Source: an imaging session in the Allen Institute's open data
# Running amplifies a few motion inputs to one cortical neuron

A neuron in the visual cortex has no fixed diet of inputs. In the cell described here, a group of synapses close to the cell body favoured one range of motion directions, and they delivered about twice as much signal when the mouse ran. Four of them supplied most of the increase. On branches in a second plane, the average response to preferred motion hardly changed. Running therefore strengthened a bias that these inputs already had at rest.

The experiment was built to look for something else: signals of surprise when a familiar sequence of images is broken. Several synapses did release extra glutamate at such breaks. Wherever the same image also appeared in its proper place, this was largely explained by what they ordinarily like to see, which for a few of them is a blank screen.

## The neuron and the experiment

An excitatory cortical neuron collects thousands of synapses on its dendrites. Each reports the firing of another cell, in the nearby cortex, the thalamus or a more distant area. A fluorescent glutamate sensor on the receiving cell's surface makes these messages visible one synapse at a time. The sensor used here, iGluSnFR4f, can detect the contents of single vesicles in the living brain (Nature Methods, 2025; PMC12904790). It shows the transmitter arriving, not the voltage that follows.

The neuron lay in the primary visual cortex of a four-month-old male wild-type mouse. It was probably a pyramidal cell, but its layer was not recorded. Two planes were imaged together for 74 minutes. The "cell-body plane" held 14 release sites, 29 to 85 µm from the cell body, 11 of them along one short stretch. The "branch plane", at a focus setting 38 µm away, held 26 sites on dendrites assigned to the same cell, at unknown distances from its body. These 40 sites are called synapses below, although some may combine close neighbours. Responses are given as percentages of a site's resting fluorescence. A calcium sensor meant to report the neuron's own firing showed no usable events, so this is an account of input alone.

The mouse was head-fixed on a disc, free to run, and had no task. For six minutes it saw brief striped gratings drifting in 14 directions, from 0° to 292.5°. A five-item sequence then repeated 1,248 times, with occasional violations. Control gratings, films and small patches for mapping visual space followed. The focus shifted after about 22 minutes, so most results come from before that point.

## The inputs agree on place but differ on motion

The synapses looked at much the same part of the world. Of 37 sites that could be mapped at the end of the session, after the focus had shifted, 28 had a receptive field, a region of the screen that drove them. Fields were typically 26° wide, a figure inflated by the 20° test patch, and lay a median of about 10° from their common centre. The typical field positions of the two planes differed by only a few degrees.

They agreed far less about what should happen there. Direction mattered to 37 of the 40 synapses, and 32 were clearly excited by a preferred grating. Neighbours 2 to 10 µm apart were hardly more alike than synapses over 30 µm apart: their tuning curves correlated at 0.07 and 0.05 on average.

On a larger scale there was some order. Near the cell body, 11 of the 13 excited synapses preferred one of five adjacent directions, from 157.5° to 247.5°. Only 5 of 19 did so in the branch plane. There, 15 of 19 leaned towards the axis running from 90° to 270°. The glutamate signal of that whole plane, which does not depend on picking out synapses, rose by 9.5% for motion along this axis and 5.0% for motion across it. The whole cell-body plane, in contrast, favoured its five directions only while the mouse ran.

The shared position is expected from the cortex's map of visual space. The two sets of dendrites may sample different populations of axons, but near the cell body the evidence comes from a few bright synapses, mostly on one stretch.

## Running amplifies several synapses near the cell body

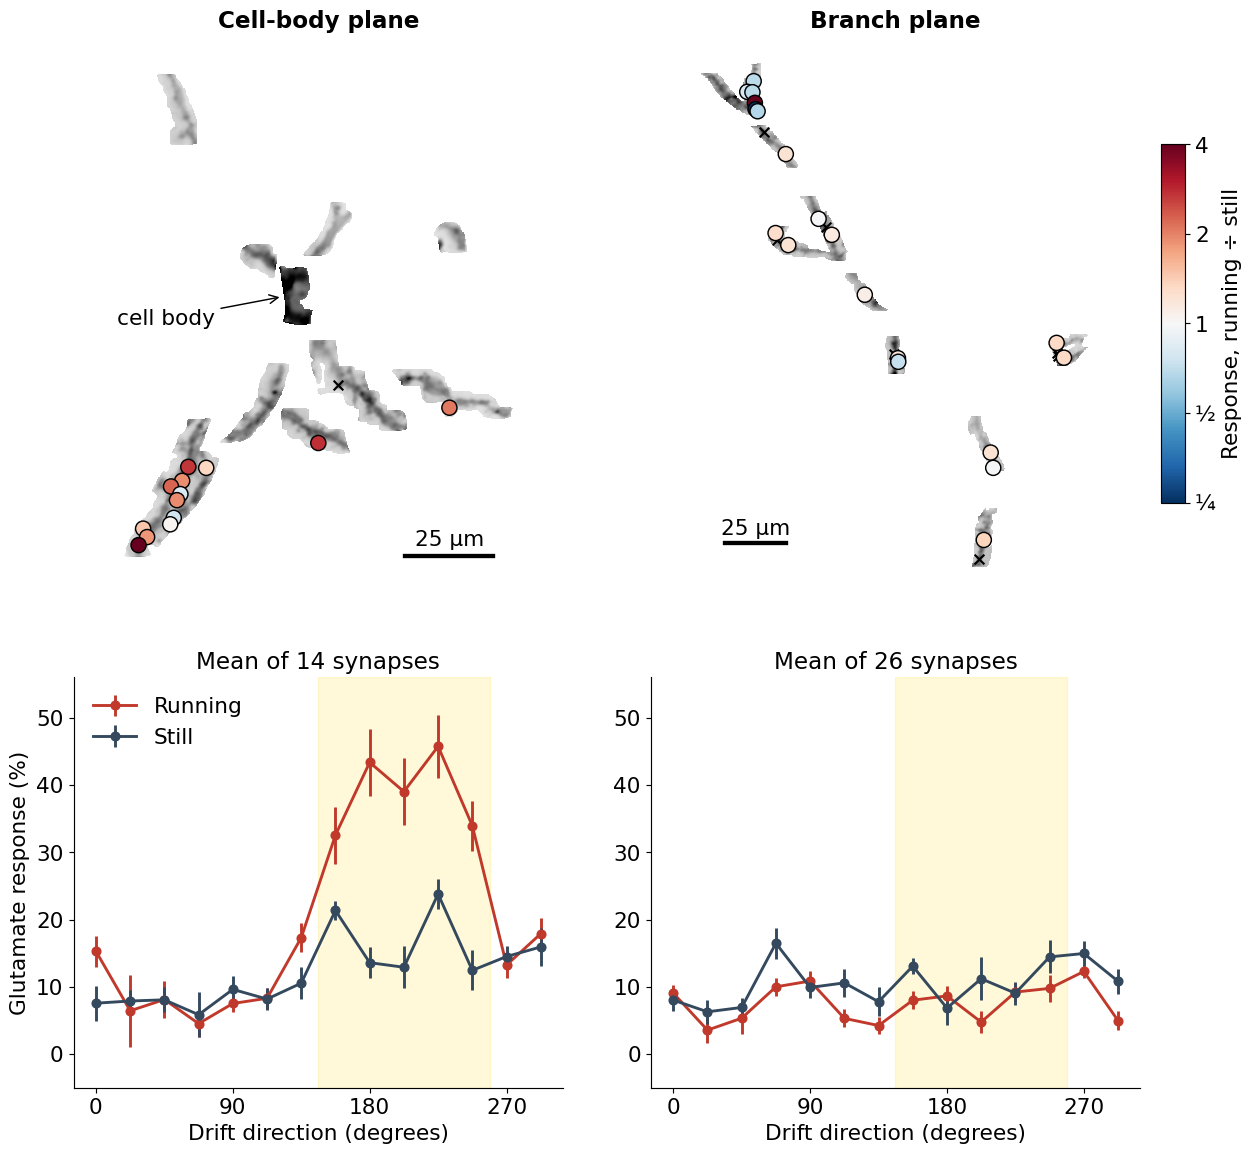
*Top: the imaged dendrites, with each excited synapse coloured by the effect of running on its preferred response. Crosses mark the remaining synapses. Bottom: mean response to each direction, with standard errors. Yellow marks the directions favoured near the cell body.*

The mouse ran for 58% of the opening gratings. Near the cell body, responses to preferred gratings were 1.9 times larger during running than during rest (95% interval 1.6 to 2.2). In the branch plane the ratio was 1.1 (0.9 to 1.3). That plane's mean curve dips during running because of the blank-screen synapses described below. Six of the 13 synapses near the cell body showed a clear individual increase, of roughly two- to fivefold, and they sat on three separate stretches of dendrite. Among the 19 in the branch plane, one clearly rose and one fell. Pairing the responses with the running record at 446 wrong time offsets never produced an effect as large.

Because the amplified synapses shared their preferences, running sharpened the bias of the combined input. For the five favoured directions, the mean response near the cell body rose from 17% to 38%. For the other nine directions it barely moved, from 10% to 11%. The favoured response also grew with speed: 17% at rest, 34% at about 10 to 25 cm/s, and 47% at higher speeds. Four synapses, two of which probably share an axon, supplied about three-quarters of the increase. All four preferred the same or an adjacent direction at rest.

Movement of the brain is an unlikely cause, since the mean brightness of the synapses in this plane between gratings differed by only about 1% between running and rest. Elapsed time explains a part, because the mouse ran more at the start. Within the first four and a half minutes, when runs and pauses alternated, the ratios were 1.6 near the cell body and 1.1 in the branch plane. About two-thirds of the increase survived allowance for time, focus and image motion together.

These few synapses probably overstate how selective the change is. Across all the imaged membrane in the cell-body plane, the favoured response rose from 2.5% to 5.1%, but the response to other directions also rose, from 2.6% to 3.9%. In the branch plane the favoured response did not change.

The inputs gave no clear warning that a run was coming. Over about 70 starts throughout the session, the mean signal rose by an uncertain 1% between 500 and 150 ms before the disc turned, and by 4% in the second afterwards. One dim synapse with no grating tuning rose by about 20% once running was under way. It may carry a signal about movement itself, although an artefact is harder to exclude at so faint a site.

Other work shows that running alters visual responses differently in different cortical cell types, and that a circuit model needs stronger feedforward drive to reproduce this (Dipoppa and colleagues, 2018; PMC5946730). Since the sensor reads transmitter, the amplification seen here is already present in what the axons deliver. The likeliest cause is that a particular set of upstream cells fires more during running. Arousal or a change of gaze could be the trigger, because neither pupil nor eye position was available.

## Two distant synapses behave like one axon

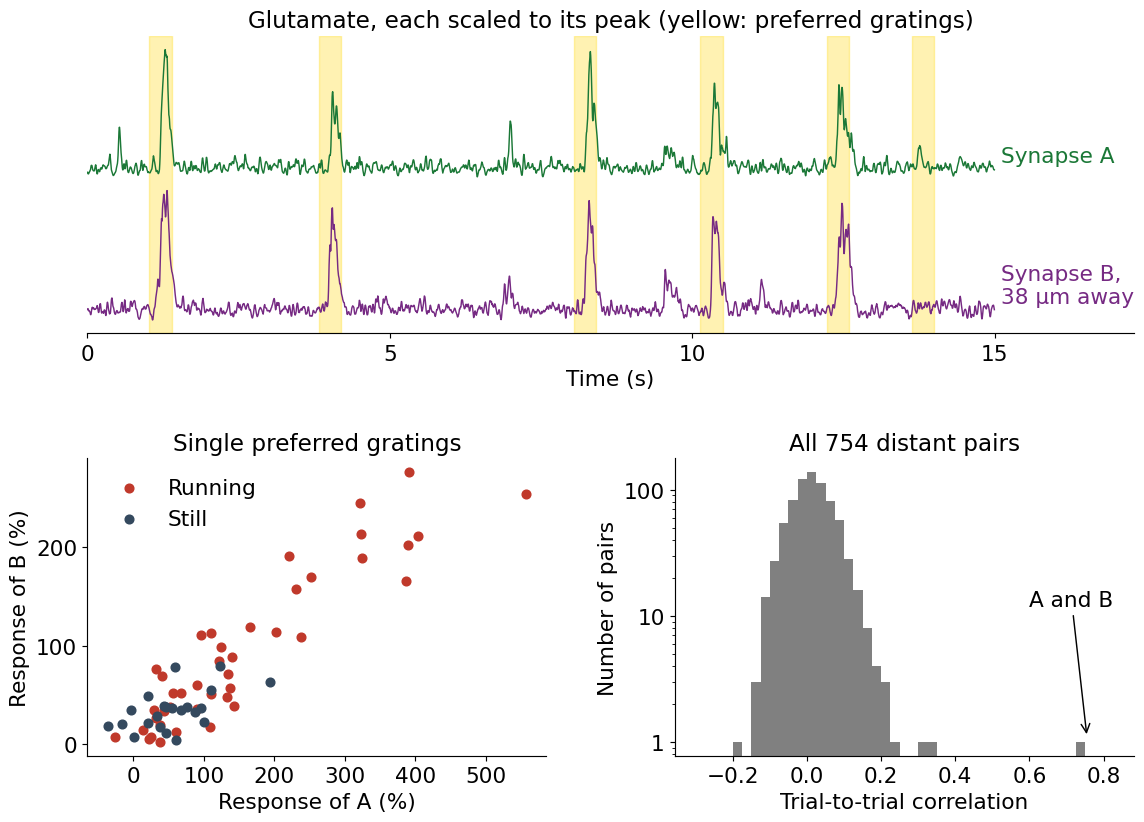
*Top: 15 seconds of release at two synapses on different stretches of dendrite. Bottom left: their responses to single preferred gratings. Bottom right: their shared variability compared with that of all other distant pairs.*

Most synapses varied independently from one showing of a grating to the next. Among 754 pairs that were more than 5 µm apart or in different planes, the median correlation of these fluctuations was 0.01. One pair reached 0.75, and the runner-up only 0.33.

The two belonged to the running-amplified group and lay 38 µm apart. Both preferred motion at 180°, with almost identical tuning curves (correlation 0.98). Their responses to preferred gratings ranged from nothing to several times resting brightness, yet they rose and fell together, with a correlation of 0.91 over 64 showings. This remained 0.89 after allowing for speed, time, image motion and the other synapses in the plane. Their fast fluctuations lined up with no measurable lag.

Similar taste does not by itself produce such coupling. Fourteen other distant pairs with closely matched tuning had a median correlation near zero and a maximum of 0.24. The pair was nearly silent during the sequence, which lacked its preferred direction, yet about 40% of the rare large events at one site also appeared at the other, against 7% by chance. More than half did so during the films, an hour into the session. Much closer neighbours seldom joined in, which argues against an optical leak.

The simplest reading is that one upstream neuron contacts this cell twice. Electron microscopy of mouse visual cortex found that about 11% of connections between layer 2/3 pyramidal cells use more than one synapse, and that double contacts lie a median of 46.5 µm apart (eLife, 2022; PMC9704804). The spacing here fits well. No axon was traced, however, and two tightly coupled upstream cells would look the same. If the reading is right, most of the variability in these strong responses comes from the sender's firing, and little from chance release at each terminal.

## Inputs arrive spread over a quarter of a second

A grating did not set off a single volley. At their preferred directions, individual synapses reached half their peak between about 90 and 330 ms after the grating appeared, with a median near 180 ms. The order was repeatable: peak times in alternate trials correlated at 0.72.

Late arrival need not mean a long pathway. One synapse peaked at 335, 305 and 155 ms for three neighbouring directions. Every grating began with its stripes in a fixed starting position and drifted at two cycles per second. A sender that needs a light or dark bar in a particular place must wait for that bar, and this probably accounts for much of the spread.

During the opening gratings, the cell-body plane as a whole led the branch plane, reaching half its early rise at 67 ms against 98 ms. But the lead was not reliable later on, and with a single repeated direction the two times were 65 and 67 ms. It may depend on the stimulus or on which synapses were in focus.

## A few synapses prefer a blank screen

Three of the 40 synapses, all in the branch plane, worked in reverse. They released glutamate while the screen was plain grey and quietened when stripes appeared. At each of them, all 14 directions gave less signal than grey, and total fluorescence fell by 11% to 28%. Two were half shut down within 75 ms and half recovered 80 to 100 ms after the grating ended. The third took 115 ms to shut down and about 250 ms to recover.

Two of the three released more on grey when the mouse ran. During the opening gratings, their gap between grey and stripes grew from 1% to 26% and from 21% to 55%, although running mattered little during the sequence.

A fourth synapse, near the cell body, was a mixed case. The opening gratings suppressed it, but only after about 230 ms, and several directions first excited it briefly. In the faster sequence it released more for 45° and 90° stripes than for grey.

Cells that are "suppressed by contrast" have long been known as a small minority in the visual system. In mouse visual cortex many are inhibitory VIP interneurons (Millman and colleagues, 2020; PMC7591255). The inputs here are glutamatergic, so this message also reaches a cortical dendrite through excitatory axons. Their senders could be thalamic cells, or cortical cells that are inhibited when strong patterns fill the screen. Either way, the neuron is actively told when there is nothing to see.

## Broken sequences mostly reveal ordinary preferences

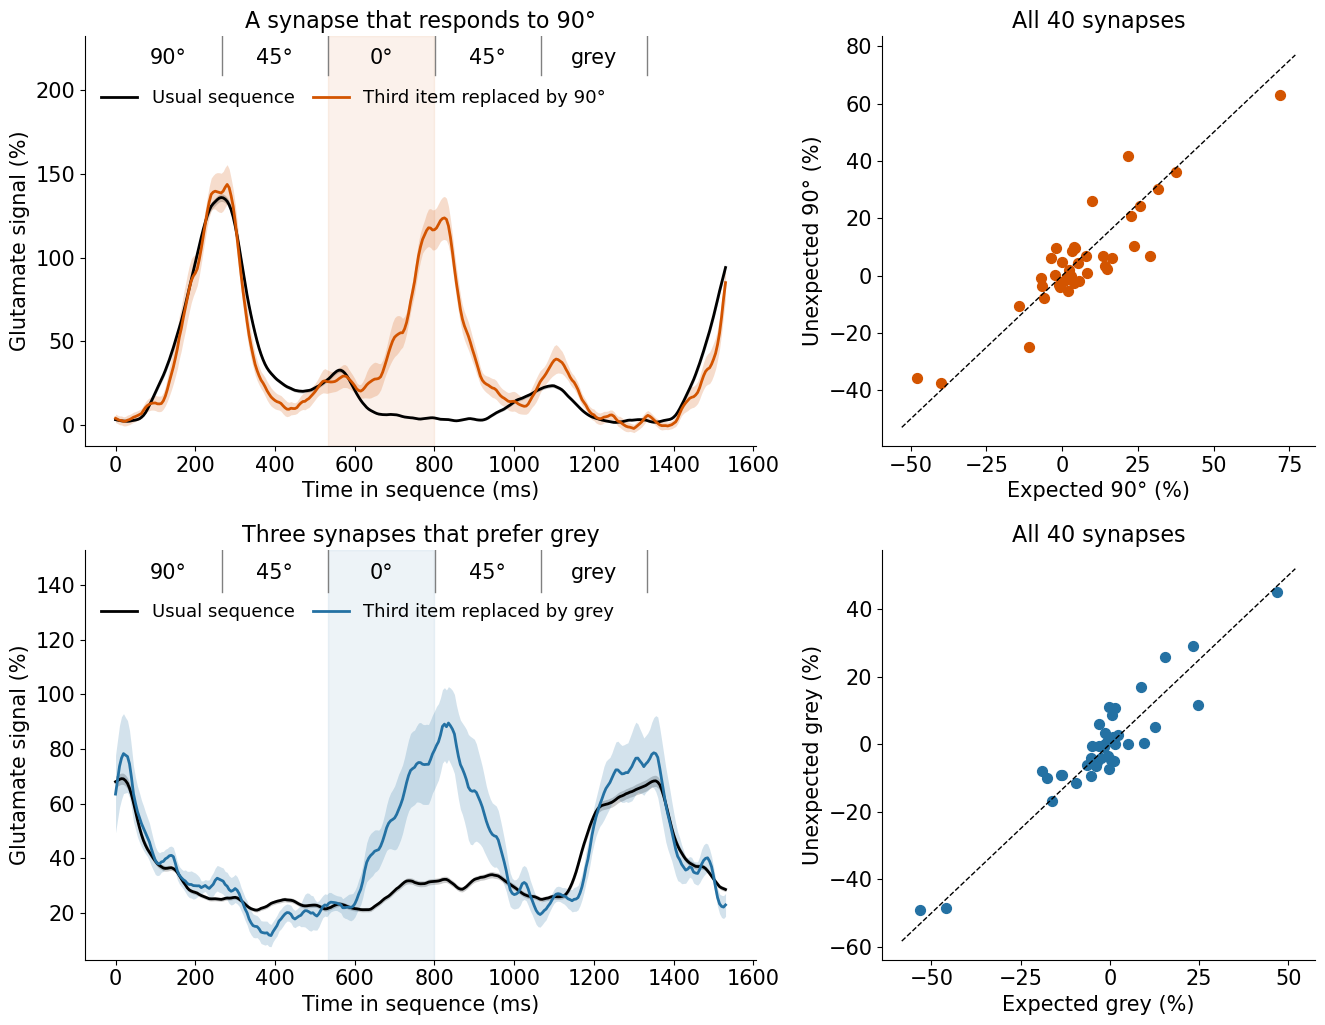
*Left: average signals through the usual sequence and through sequences with the third item replaced. Right: each synapse's response to the same image when expected and when unexpected, both measured against its response to the usual third item. Dashed lines mark equality.*

The sequence ran 90°, 45°, 0°, 45°, grey, with each item lasting 267 ms. In 11% of repeats the third item was replaced, in one of four ways. The first 15 minutes held 18 to 23 examples of each. Whether the mouse had met this sequence on earlier days is not recorded.

An out-of-place 90° grating raised release at 11 synapses and lowered it at three, which looks like an error signal. But the same grating in its proper place, at the start of the sequence, did almost the same thing. The two patterns of response correlated at 0.90 across synapses, and the unexpected one was slightly weaker, at 0.84 times the expected one. Over the full 28 minutes two synapses did favour the unexpected grating, and six gave it less. Some differences are to be expected, since the proper 90° follows grey and the misplaced one follows stripes.

Replacing the third item with grey is a cleaner test, because expected and unexpected grey both follow a 45° grating. The three synapses that increased their release most at this omission were the three blank-screen synapses. They rose by 33% for unexpected grey and 29% for expected grey, a difference well within chance. Across all 40 synapses the two responses correlated at 0.94, and none reliably told them apart. What looks like a report of a missing image is the lifting of suppression.

Recent history did leave one mark. When the third item was replaced by 45°, so that one direction ran for 800 ms, the mean signal changed little during the repeat. In the following grey period it was 4% higher than usual (p = 0.0008, one of 12 comparisons), and over 30% higher at two synapses. The effect appeared both during running and at rest. Its timing suggests a rebound in upstream cells after prolonged stimulation, though a delayed response to the violation cannot be excluded.

A preprint on layer 2/3 neurons likewise found no error response to substituted gratings. It did find extra activity when a grating was held on screen in place of the next one, but only after days of training (bioRxiv, 2024; PMC10849505). The present neuron's sampled inputs may simply not have had enough experience, and the cell could still compute an error from inhibition that this sensor cannot see.

## One synapse bursts after a flash

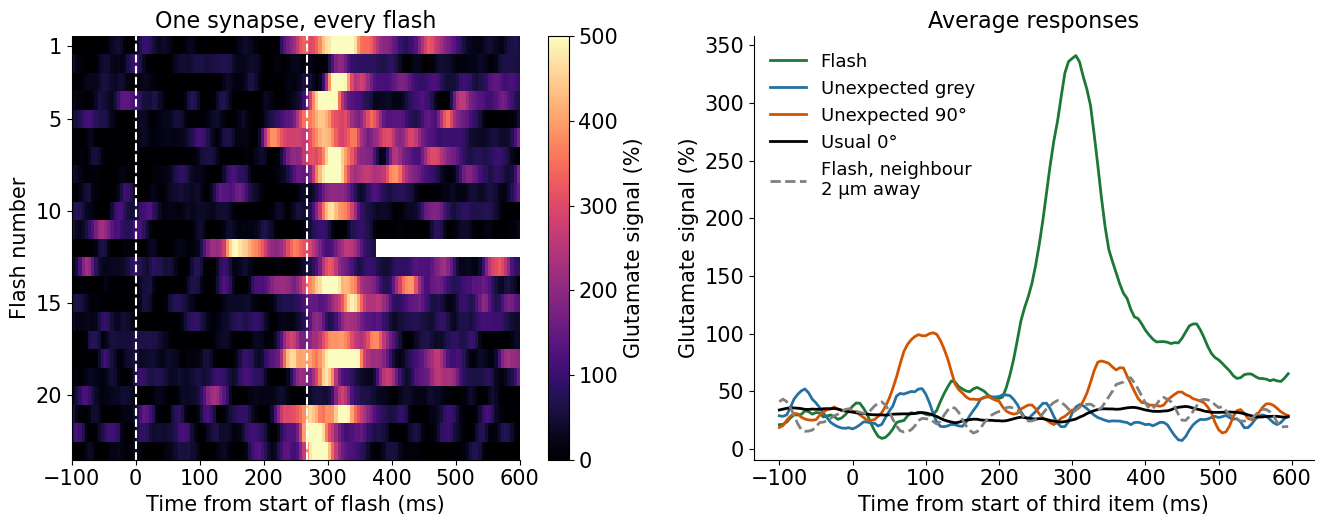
*Left: one synapse's response to 23 successive flashes. Dashed lines mark the start and end of the flash, and the white strip is a gap in imaging. Right: its average response to different third items, and the flash response of a close neighbour.*

The fourth kind of violation had no stripes. The whole screen brightened and dimmed again, a slow flash whose faint stray light peaked in the microscope at about 130 ms. At least eight synapses fell below their usual level and six rose. One of those six, near the cell body, gave a burst about 320% above its usual level, four times its peak response to the best of the opening gratings.

The burst came on 19 of the first 23 flashes, but on only one of the 61 other violations. It was also precisely timed. It peaked 305 ms after the flash began, varied by only about 20 ms (standard deviation) between trials, and stayed above half its height for about 80 ms. It was already rising before the next grating appeared, and it occurred whether the mouse ran or sat. Stray light cannot explain it, since the light had gone by then and a synapse 2 µm away did not respond. After the focus shift the site dimmed and the burst shrank to a quarter.

The sender is probably a cell that fires as light fades. This remains a guess, because the flash never appeared as an expected event. The synapse gave a much smaller, earlier response to the misplaced 90° grating, about 70%, and little to the other two violations, so it is no general detector of surprise.

## How far this reaches

These are 40 of the most visible inputs to one neuron in one mouse, and the running result rests on six minutes of gratings. When the gratings returned about half an hour later, the mouse was almost always still, the tissue had drifted, and tuning at the same sites matched the earlier tuning only weakly (median correlation 0.37). The combined input near the cell body still favoured the same directions, but mainly through one site that had been weak before. One stretch of the branch plane also brightened abruptly at 22 minutes, possibly from light damage. None of these later changes can be read as learning.

Within those limits, the neuron received several distinct accounts of one patch of the world: which way it moved, whether it was blank, and probably whether its brightness changed. Running multiplied a few of those messages severalfold, whereas an image out of order drew much the same response as it did in its proper place.

